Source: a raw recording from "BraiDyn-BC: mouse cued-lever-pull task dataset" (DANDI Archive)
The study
25 water-restricted, head-fixed mice were imaged over 15 sessions while learning to pull a lever with the right forelimb within 1 s of a tone and hold it for water. The dataset asks how cortex-wide activity relates to movement and to behavioural change during learning.

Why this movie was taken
It is one excerpt of many, not chosen for its content: training day 2, awake female VGluT1-Cre::Ai162 mouse, 110 days old. GCaMP6s in excitatory neurons reports population calcium through the intact skull, not single cells. Olfactory bulbs are at top, visual cortex at bottom, left hemisphere on the left. Left panel: blue-excited fluorescence. Right panel: blue minus violet dF/F against each pixel's 25th percentile, -5.2% (black) to +18.0% (white); some blood-flow signal remains on vessels. Clip 0-59.4 s, 199 frames, about 0.3 s apart, each averaging 9 raw frames, so faster changes are blurred. No spatial scale. Tones at 3.9, 19.7 and 38.7 s (successful pulls; water at 4.0, 20.0, 38.8 s) and 27.1 s (missed). Lever pulls and licks also occur outside trials, including pulls at 9.0-9.5, 12.9-14.8, 33.5-34.6, 45.8-46.9 and 57.0-58.0 s.

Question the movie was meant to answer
Does activity across dorsal cortex change around tones, pulls, licks, water and body movement, and if so where and when?

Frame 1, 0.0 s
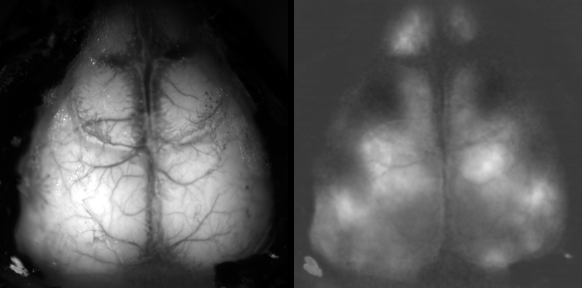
The system is the dorsal cortex of an awake, head-fixed mouse, seen through intact skull, with the olfactory bulbs ahead of it. Excitatory VGluT1 neurons carry GCaMP6s, so each pixel pools calcium from many cell bodies and their dendrites and axons. Spiking and synaptic input admit calcium, and the slow sensor stretches brief bursts. Motor cortex helps drive the forelimb, somatosensory cortex receives touch and body-position input, and visual and retrosplenial areas lie behind; callosal axons link the hemispheres. The experiment asks how these areas respond as a thirsty, early-stage learner hears tones, pulls for water and licks.

No tone has sounded yet, but the cortex is already active and regionally patterned. GCaMP signal is high in paired central patches, probably limb and trunk somatosensory cortex, and in paired patches farther back and to the side, perhaps barrel or neighbouring sensory cortex. The right central patch is compact, while the left is broader, so the hemispheres are only partly matched. Medial frontal cortex is moderately raised, lateral frontal cortex sits near or below baseline, and the left olfactory bulb exceeds the right. Ongoing movement, whisking or sniffing could produce this pattern, though one frame cannot tell which. Dark vessel lines reflect blood absorption, not silent neurons.

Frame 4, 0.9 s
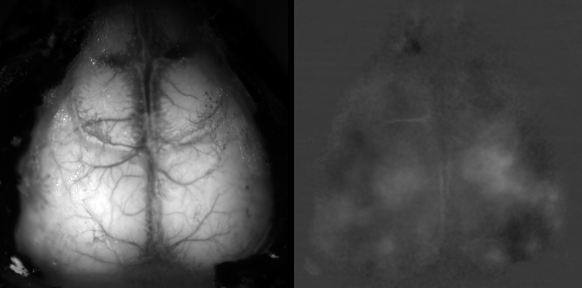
The bout of cortical activity present at the start is ending, and the excitatory populations return toward baseline at different rates. Visual and neighbouring posterior cortex drops first, within about 0.3 s, and right posterolateral cortex then dips below baseline. Medial frontal cortex and the front-outer part of the left central patch are mostly gone by 0.6 s. The olfactory bulbs fade over the same period, the left ending slightly below baseline. Right somatosensory cortex holds on longest, in a band reaching toward probable barrel cortex, with only a faint left counterpart.

Because GCaMP6s releases calcium slowly, most firing had probably already fallen near the clip's start, while lingering right-sided input, perhaps from body or whiskers, may sustain that side. The end of a movement or a drop in arousal could explain the decline; no tone or listed pull coincides with it. Thin bright lines now following vessels are probably uncorrected blood-flow signal, which could also contribute to the dips.

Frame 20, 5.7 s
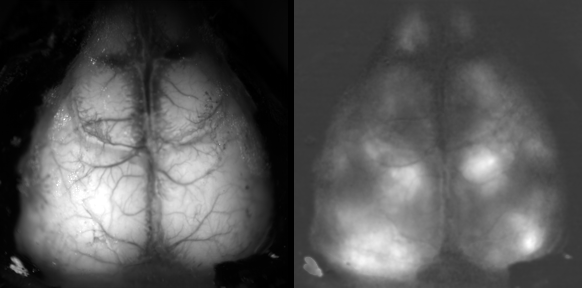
The cortex passes from scattered ongoing activity into a broad, bilateral response around the first rewarded pull. Visual cortex and right probable barrel cortex are already rising by 2.4 to 3.3 s, so the 3.9 s tone did not start their activity, while right central somatosensory cortex and the olfactory bulbs dip.

By 4.2 s, frontal and somatosensory neurons have joined on both sides. Paired central patches then sharpen by 4.8 s and stay strong at 5.7 s, probably reflecting limb or trunk movement and its sensory return. Water follows the tone by only 0.1 s, so hearing, pulling and licking cannot be separated here, and the two-sided pattern suggests more than right-forelimb control. By 5.7 s frontal activity has eased, the bulbs have rebounded, and posterior cortex surges, broadly on the left but focally on the right; continued body movement, sniffing or arousal could contribute. The brief flare along midline vessels is probably blood-flow or brain-motion signal.

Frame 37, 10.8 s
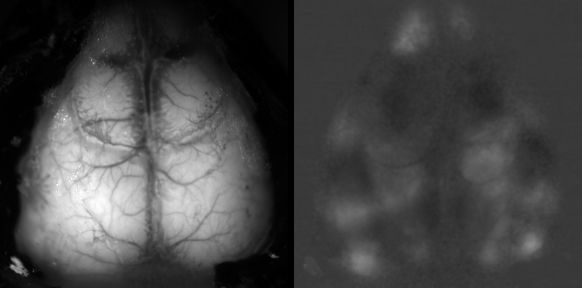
The cortex lets the first response fade and then mounts a second two-sided bout that begins between pulls, so neither tone nor water is needed for this pattern. Licking stops at 6.5 s and the lever is released at 7.1 s, as visual cortex quiets. From 7.5 s central somatosensory activity climbs again and spreads forward and outward, perhaps from hindlimb or trunk into forelimb territory. It is strong by 8.4 s, before the 9.0 to 9.5 s pull, and the load sensor records the clip's strongest body movement at 8 to 10 s, so lever release and posture changes probably contribute alongside the pull.

Lateral frontal cortex meanwhile falls below baseline, perhaps through reduced drive or residual blood absorption, and the left olfactory bulb brightens. Posterolateral cortex strengthens by 9.0 s, and left visual cortex surges by 9.9 s. The first posterior surge peaked at 6.0 s with the lever still held, and this one peaks just after a brief pull, so continuing movement or arousal explains both better than the end of a pull.

By 10.8 s most populations have collapsed toward baseline, leaving the bulbs, a faint right central patch and small posterior foci. The flare along midline vessels peaks at 9.3 s, again probably blood flow or brain motion.

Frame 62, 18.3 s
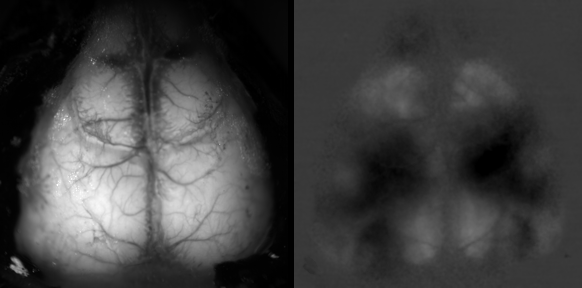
The cortex goes through a third movement-linked bout, then settles into a state organised quite differently. Left visual cortex surges almost alone at 12.0 s; right visual, medial posterior and lateral populations join by 12.6 s around a central somatosensory dip, just before the 12.9 s pull, so a posterior surge can precede a pull. By 13.2 s frontal and somatosensory neurons have joined on both sides. Frontal activity then eases while paired central somatosensory patches and the bulbs persist to 15.0 s, repeating the order seen around the first pull.

Most of dorsal cortex falls below baseline by 15.9 s. Visual and somatosensory cortex are about equally low at 16.5 s, but only somatosensory cortex stays there, probably because the body is still and sensory return has stopped, though delayed blood absorption could contribute. Visual patches recover at 17.1 s, and at 17.7 to 18.0 s visual, medial posterior and frontal populations surge together on both sides. By 18.3 s the visual part has gone, leaving frontal and midline retrosplenial or medial visual areas raised and the bulbs dim. Body movement is near its lowest, so an internal or eye-related drive is plausible. In other mice frontal cortex also fluctuates strongly at rest, but becomes less synchronised with posterior cortex during sustained rest [PMC10592480].

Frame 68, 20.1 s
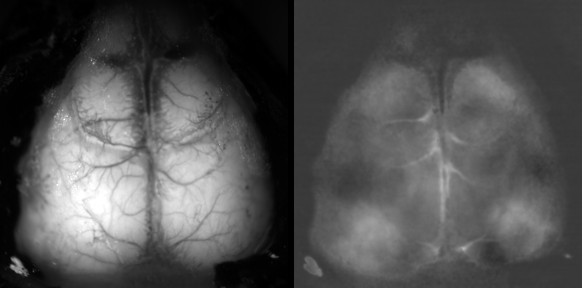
The cortex drops into a deep trough, then switches into a broad two-sided response around the second rewarded pull. Frontal-retrosplenial co-activity collapses by 18.6 s, so it was a brief episode rather than a state held until the tone. Somatosensory and posterior populations bottom out at 18.9 to 19.2 s, while front-outer frontal cortex stays mildly active. Reduced firing during stillness probably contributes, though residual blood absorption may deepen the dip.

Frontal activity begins recovering at about 19.5 s, within one averaging window of the 19.7 s tone, so their order is uncertain. By 19.8 s paired posterolateral foci, probably higher visual or neighbouring barrel cortex, ignite along with midline cortex, while central somatosensory cortex still lags. The pull begins at 19.9 s, within this same window, so sound-evoked arousal, whisking and the first effects of the movement itself cannot be told apart here; somatosensory return then follows.

By 20.1 s activity spreads into lateral visual cortex and central somatosensory populations rise above baseline, as licking begins. The frontal recovery precedes the water at 20.0 s, so water did not start it. The vessel flare recurs, again suggesting blood-flow or brain-motion signal.

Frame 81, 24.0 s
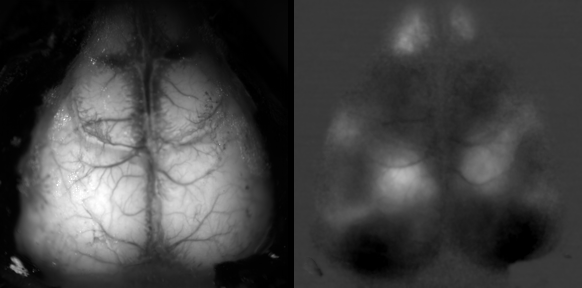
The cortex first peaks at the back, then turns the response to the second rewarded pull into a selective somatosensory state. At 20.4 s visual populations on both sides surge to about 15 to 17% above baseline together with medial posterior cortex, while lateral patches stay low. This is mostly over by 21.0 s, when paired central somatosensory patches dominate as the mouse pulls again and licks.

These patches weaken by 21.9 s but surge again to a new peak at 23.1 s, so the later activity is not just slow GCaMP decay. Licking stops at 22.3 s and the lever is released at 22.4 s, so this renewal probably reflects the forelimb returning or the trunk and hindlimbs readjusting after drinking, as activity also rose after the 7.1 s release. The right patch extends forward and outward, perhaps into forelimb territory, and posterolateral bands brighten with it. The bulbs brighten through 23.4 s, consistent with sniffing.

Visual cortex falls below baseline, partly recovers at 23.4 s, then reaches its deepest trough at 24.0 s as frontal cortex also dips. That rebound argues against a single delayed blood-flow wave, though blood absorption may still contribute alongside reduced visual drive.

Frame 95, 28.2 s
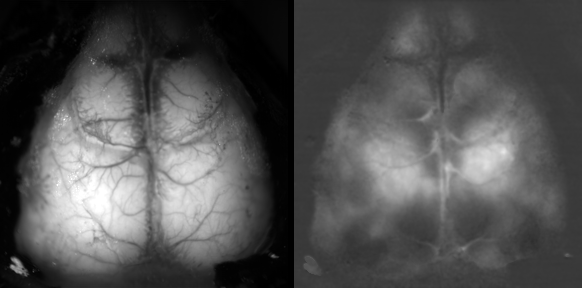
The cortex swaps a somatosensory state for a visual one, then starts a new sensorimotor bout before the missed tone at 27.1 s. Central somatosensory patches and the bulbs fade by 24.6 s as the visual trough lifts. Visual populations surge from 25.2 s on the right and on both sides by 25.5 s, stronger on the right, and persist at 26.1 s while most other cortex sits near baseline and the body is nearly still. Such isolation suggests a visual drive, an internal rebound or an eye movement, to which neurons across mouse visual areas respond [PMC10506534], rather than general arousal.

Licking begins at 26.4 s, and by 26.7 s paired central and lateral frontal populations have ignited while visual activity wanes, so this bout accompanies licking and was not started by the tone. Frontal and lateral activity stays high through 27.6 s, then eases by 27.9 s, after licking ends at 27.2 s. At 28.2 s frontal activity is rising again and the central patches broaden toward the midline as a late pull begins at 28.3 s, too late for water. The pattern therefore needs no reward. The bulbs recover from a dip, and the vessel flare returns, so it is not specific to reward either.

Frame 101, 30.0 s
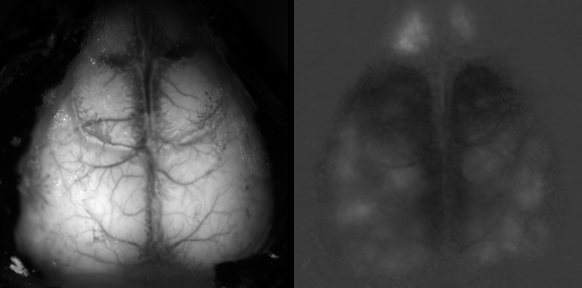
The cortex drives a late, unrewarded pull, then shuts down from front to back. The lever is pulled from 28.3 to 29.5 s with a brief lick, and at 28.5 s frontal and lateral populations surge while the central somatosensory patches peak, so the easing at 27.9 s was only a pause between licking and pulling. The pull produces this broad pattern without any water.

Frontal activity falls first, largely gone by 29.4 s and below baseline on both sides by 29.7 s. Central patches outlast it until about 29.7 s, just after the lever is released, and posterolateral foci, probably barrel or neighbouring sensory cortex, still glow at 30.0 s. Motor drive may stop before sensory input and slow GCaMP decay have run out, while delayed blood absorption could deepen the frontal and midline trough. The bulbs stay bright throughout, so they are not simply following the cortex; continued sniffing is possible.

The vessel flare appears with the start of the pull and largely vanishes between 28.5 and 28.8 s. The brain shows almost no sideways displacement as it does so, leaving a rapid change in venous blood or a small up-and-down brain movement as possible causes.

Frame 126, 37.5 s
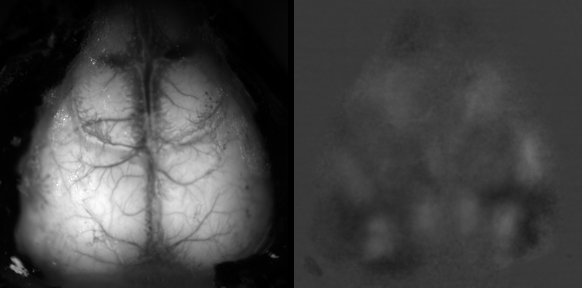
The cortex enters another post-movement trough, breaks it with a visual burst, and then a broad response accompanies an uncued pull. By 31.2 s central and lateral somatosensory populations are far below baseline on both sides, while paired posterolateral visual foci glow and frontal and midline cortex is spared. Body movement is minimal at 30 to 32 s, so stillness probably removes sensory return while other networks stay active; blood absorption may deepen the trough.

At 33.0 s visual populations surge on both sides to about 11 to 14%, with frontal and medial posterior cortex raised and somatosensory cortex still below baseline. This resembles 18.0 s, and it starts before the 33.5 s pull, so it is neither a result of that pull nor the tail of a somatosensory bout. By 33.6 s, as pulling and licking begin, activity is broad and bilateral and the vessel flare is back.

After the pull, at 35.1 s, central somatosensory patches dominate while frontal cortex dips, repeating the earlier order. These weaken by 36.3 s, the left staying broader, perhaps through lingering body input. By 37.5 s they are gone, leaving paired posterior foci, weak frontal activity and a right lateral focus, perhaps barrel cortex. The bulbs dim in the trough and brighten after the pull, so sniffing may accompany movement.

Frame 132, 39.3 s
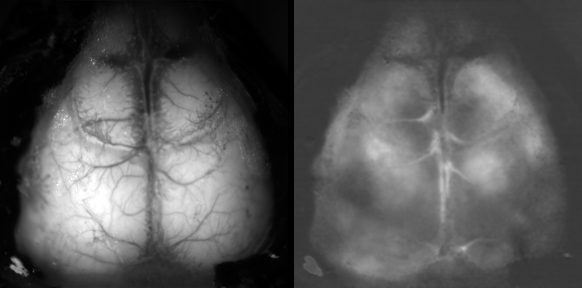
The visual cortex fires a brief, isolated burst before the tone, and a sensorimotor response then builds around the third rewarded pull. At 37.8 s visual populations surge on both sides and retrosplenial cortex rises modestly, while central somatosensory cortex sits at or below baseline. As at 25.5 and 33.0 s, this points to visual input or an internal event rather than general activation. The surge is mostly gone by 38.4 s, when frontal and lateral cortex dip too; reduced firing and blood absorption may both contribute.

Tone, pull, licking and water all fall at 38.7 to 38.8 s, within one averaging window, and in it central patches already rise clearly while frontal cortex has only climbed back from its dip. That differs from the frontal-first order at 19.7 s, so no fixed sequence follows the tone. The vessel flare is already strong as the body starts to move. By 39.3 s frontal, lateral and central somatosensory populations are strongly active while visual cortex stays modest. Frontal activity is stronger on the right, as in earlier bouts, so this standing bias says little about the right-forelimb pull; activity on both sides fits licking and posture as well as forelimb control.

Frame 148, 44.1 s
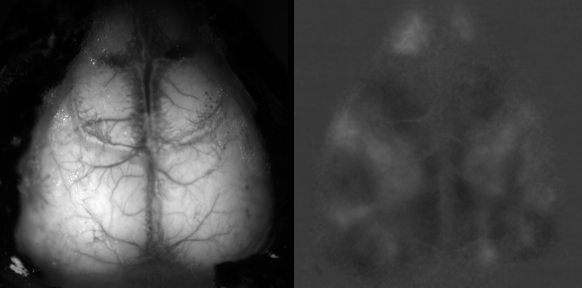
The cortex narrows the response to the third rewarded pull into somatosensory cortex, where the active territory shifts before switching off. The mouse holds the lever until 42.9 s and licks until 42.6 s. The right central patch peaks sharply at 39.9 to 40.2 s, while the left divides into a back-inner and a front-outer focus, probably hindlimb or trunk and forelimb territory. The strongest patch lies on the same side as the pulling limb, so left-body posture probably contributes more to it than the pull.

Frontal activity fades by 41.7 s and visual cortex returns to baseline, dipping at its right edge. Central somatosensory activity instead holds a plateau through the long pull and drinking. From 42.9 to 43.5 s, as licking stops and the lever is released, the right peak moves forward and outward into probable forelimb territory and posterolateral sensory bands rise on both sides. Similar spread followed the 22.4 s release, so forelimb return, whisking or a posture change at release is a likely source.

By 44.1 s these populations are near baseline and lateral frontal cortex is below it, suggesting movement and its sensory return stopped together. The left bulb stays bright, so sniffing may continue.

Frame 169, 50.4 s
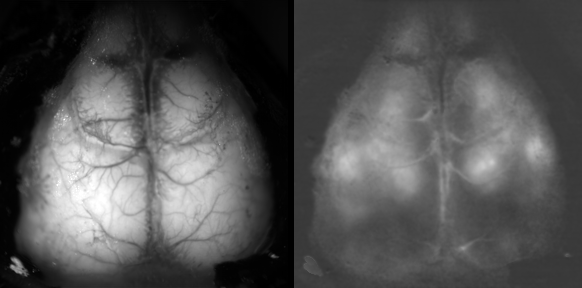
The cortex again fires a visual burst between movements, then runs two sensorimotor bouts, each with an uncued pull. At 45.0 s visual populations surge on both sides, strongest on the right, while frontal and central somatosensory cortex is quiet. As at 33.0 and 37.8 s, this comes shortly before the next pull, so a preparatory change, an eye movement or an internal event is plausible.

During the 45.8 to 46.9 s pull, at 46.2 s, central somatosensory and frontal populations are active on both sides and visual activity shrinks to posterior foci. By 47.4 s frontal cortex has faded, somatosensory and posterolateral bands linger, and the bulbs peak, perhaps with sniffing.

Midline and posterior cortex is lowest at 49.2 s, yet a right lateral focus, probably whisker or face cortex, is already active. Licking starts at 49.9 s and the lever is pulled from 50.0 to 51.0 s. By 50.4 s the lateral focus has strengthened, matched on the left, alongside frontal and central activity. The right focus therefore leads both lick contacts and pull by about 0.7 s; whisking or facial movement before the tongue reaches the spout may drive it.

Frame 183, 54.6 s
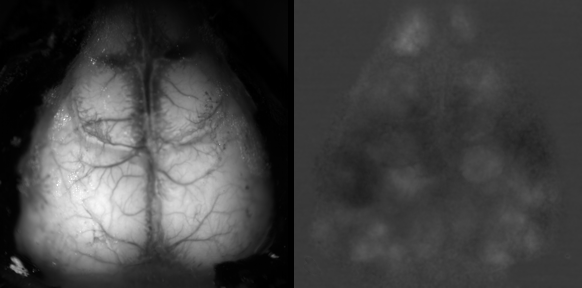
The cortex builds its strongest response of the clip so far during a second uncued pull, then shuts down. By 51.0 s, as the previous pull ends, lateral foci and frontal activity weaken while paired central somatosensory patches persist. Both sides of visual cortex dip below baseline at 51.3 to 51.6 s, during a very brief pull at 51.5 s, and the central patches broaden by 51.9 s, before the main pull of 52.4 to 53.2 s. They peak at 52.5 to 53.1 s with frontal cortex, right posterolateral cortex and lateral cortex all high. Body movement is also strong at 52 to 54 s, so a large posture change probably adds to the pull and its brief licking. Lateral cortex joins after the central patches this time, whereas it led at 49.2 s, so the order across the body map is not fixed.

The vessel flare largely vanishes between 52.5 and 53.1 s while the central patches hold their peak, so it cannot explain them. Visual activity recovers before they fade, so its rise need not wait for somatosensory activity to end.

By 54.0 s frontal cortex is near baseline. At 54.6 s lateral somatosensory cortex is below baseline, leaving faint central patches, scattered visual foci and a bright left bulb, consistent with movement stopping while sniffing continues.

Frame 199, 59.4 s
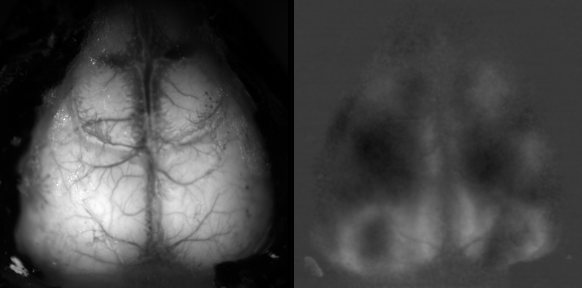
The cortex runs one more cycle from frontal-visual activity through an uncued pull to a posterior burst. By 55.5 s, 1.5 s before the pull, lateral frontal populations are active on both sides with right visual cortex, which peaks at 55.8 s. At 56.1 s retrosplenial or medial visual areas and lateral face or whisker bands have joined, while central somatosensory cortex stays near baseline. In other mice pulling a lever on their own, limb somatosensory activity predicts the pull best [PMC9671502], so this may be whisking, an eye movement or an internal state rather than preparation; one cycle cannot decide.

As pull and licking begin at 57.0 s, activity is broad and the vessel flare returns. By 57.9 s frontal activity has faded and paired somatosensory patches dominate, stretching toward probable forelimb territory, while the bulbs brighten.

These patches weaken by 58.5 s, when frontal and medial posterior cortex are below baseline. At 59.1 s visual, medial posterior and posterolateral populations burst on both sides while somatosensory cortex sinks. By 59.4 s the burst has largely collapsed, fastest in the left visual core, which leaves a ring of activity around it, perhaps higher visual areas around primary visual cortex. Somatosensory cortex is in a moderate trough, probably from lost sensory return plus blood absorption.

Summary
Dorsal cortex alternated between movement-linked bouts and quieter states. Motor neurons help drive movement, and touch and body-position input return to somatosensory cortex; GCaMP6s reports the pooled calcium with a slow decay. An ongoing bout faded by 0.9 s. Broad two-sided activity then accompanied the rewarded pulls (from about 3.9, 19.7 and 38.7 s), the uncued or late pulls (9.3, 13.2, 28.5, 33.6, 46.2, 50.4, 52.8 and 57.0 s) and licking without a pull (26.4-27.2 s); it was largest at 52.8 s. Central somatosensory activity also renewed around lever release after each rewarded pull (7.5-8.4, 22.5-23.4 and 42.9-43.5 s), its right focus spreading or shifting forward. Frontal populations usually faded first, while paired central somatosensory patches, probably limb and trunk territory, lasted longer. These then often fell into troughs (15.9-19.5, 30.3-33.3 and, more shallowly, 59.4 s), probably from lost sensory return plus some blood absorption. Visual cortex followed its own course, bursting with somatosensory cortex near or below baseline at 12.0, 17.7-18.0, 25.8, 33.0, 37.8, 45.3, 55.8 and 59.1 s. The olfactory bulbs were often bright during or after bouts and dim in troughs.

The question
Partly answered. Cortical activity clearly changes around pulls: frontal, lateral and somatosensory areas rise on both sides, then central somatosensory cortex dominates (4.2-5.7, 13.2-15.0, 20.1-21.3, 33.6-35.1, 39.3-40.2 and 57.0-57.9 s). Averaged over 2 s, the load sensor follows central somatosensory activity closely (r = 0.80). Uncued pulls and licking show that neither tone nor water is required. Tone effects are unresolved: activity began before the 3.9 and 27.1 s tones, and at 19.7 and 38.7 s the pull came 0.1-0.2 s after the tone, within an averaging window or so. Water follows successful tones within 0.1-0.3 s, so reward, pull and licking cannot be separated there. Licks, pulls and body load were recorded, but whisking, sniffing, eye movement and posture are inferred. One early session cannot show learning.

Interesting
1. Isolated visual bursts did not simply mark the end of somatosensory bouts. The seven at 12.0-55.8 s came 2.4-3.5 s after the last pull or lick bout, and six of them only 0.5-1.2 s before the next. They could be eye movement, changed visual input or an internal event before action. In a resting session of the same mouse, without tones or water, visual bursts were frequent and some occurred with little body movement, so the task is not needed. The repetition is convincing, the link to upcoming movement rests on few events, and the cause is unknown; pupil and eye tracking, and recording in darkness, would test it.

2. Within somatosensory troughs, frontal and medial posterior areas rose together with visual cortex (18.0 and 33.0 s), and at 59.4 s a fading posterior burst left a ring around a quieter left visual core. This may be a resting cortical event in which primary and higher visual areas separate. In other mice frontal cortex fluctuates strongly at rest but becomes less synchronised with posterior cortex [PMC10592480], so it is not clearly a known rest network. Retinotopic mapping, face video and better blood-flow correction during stillness would help.

3. The left olfactory bulb signal trailed central somatosensory activity by about 0.6 s, with a similar lag in two other sessions of this mouse, and stayed bright as bouts ended (30.0, 44.1 and 54.6 s). Sniffing may continue briefly after movement. This is tentative, since blood flow could contribute; breathing recordings and a calcium-insensitive fluorophore control would test it.

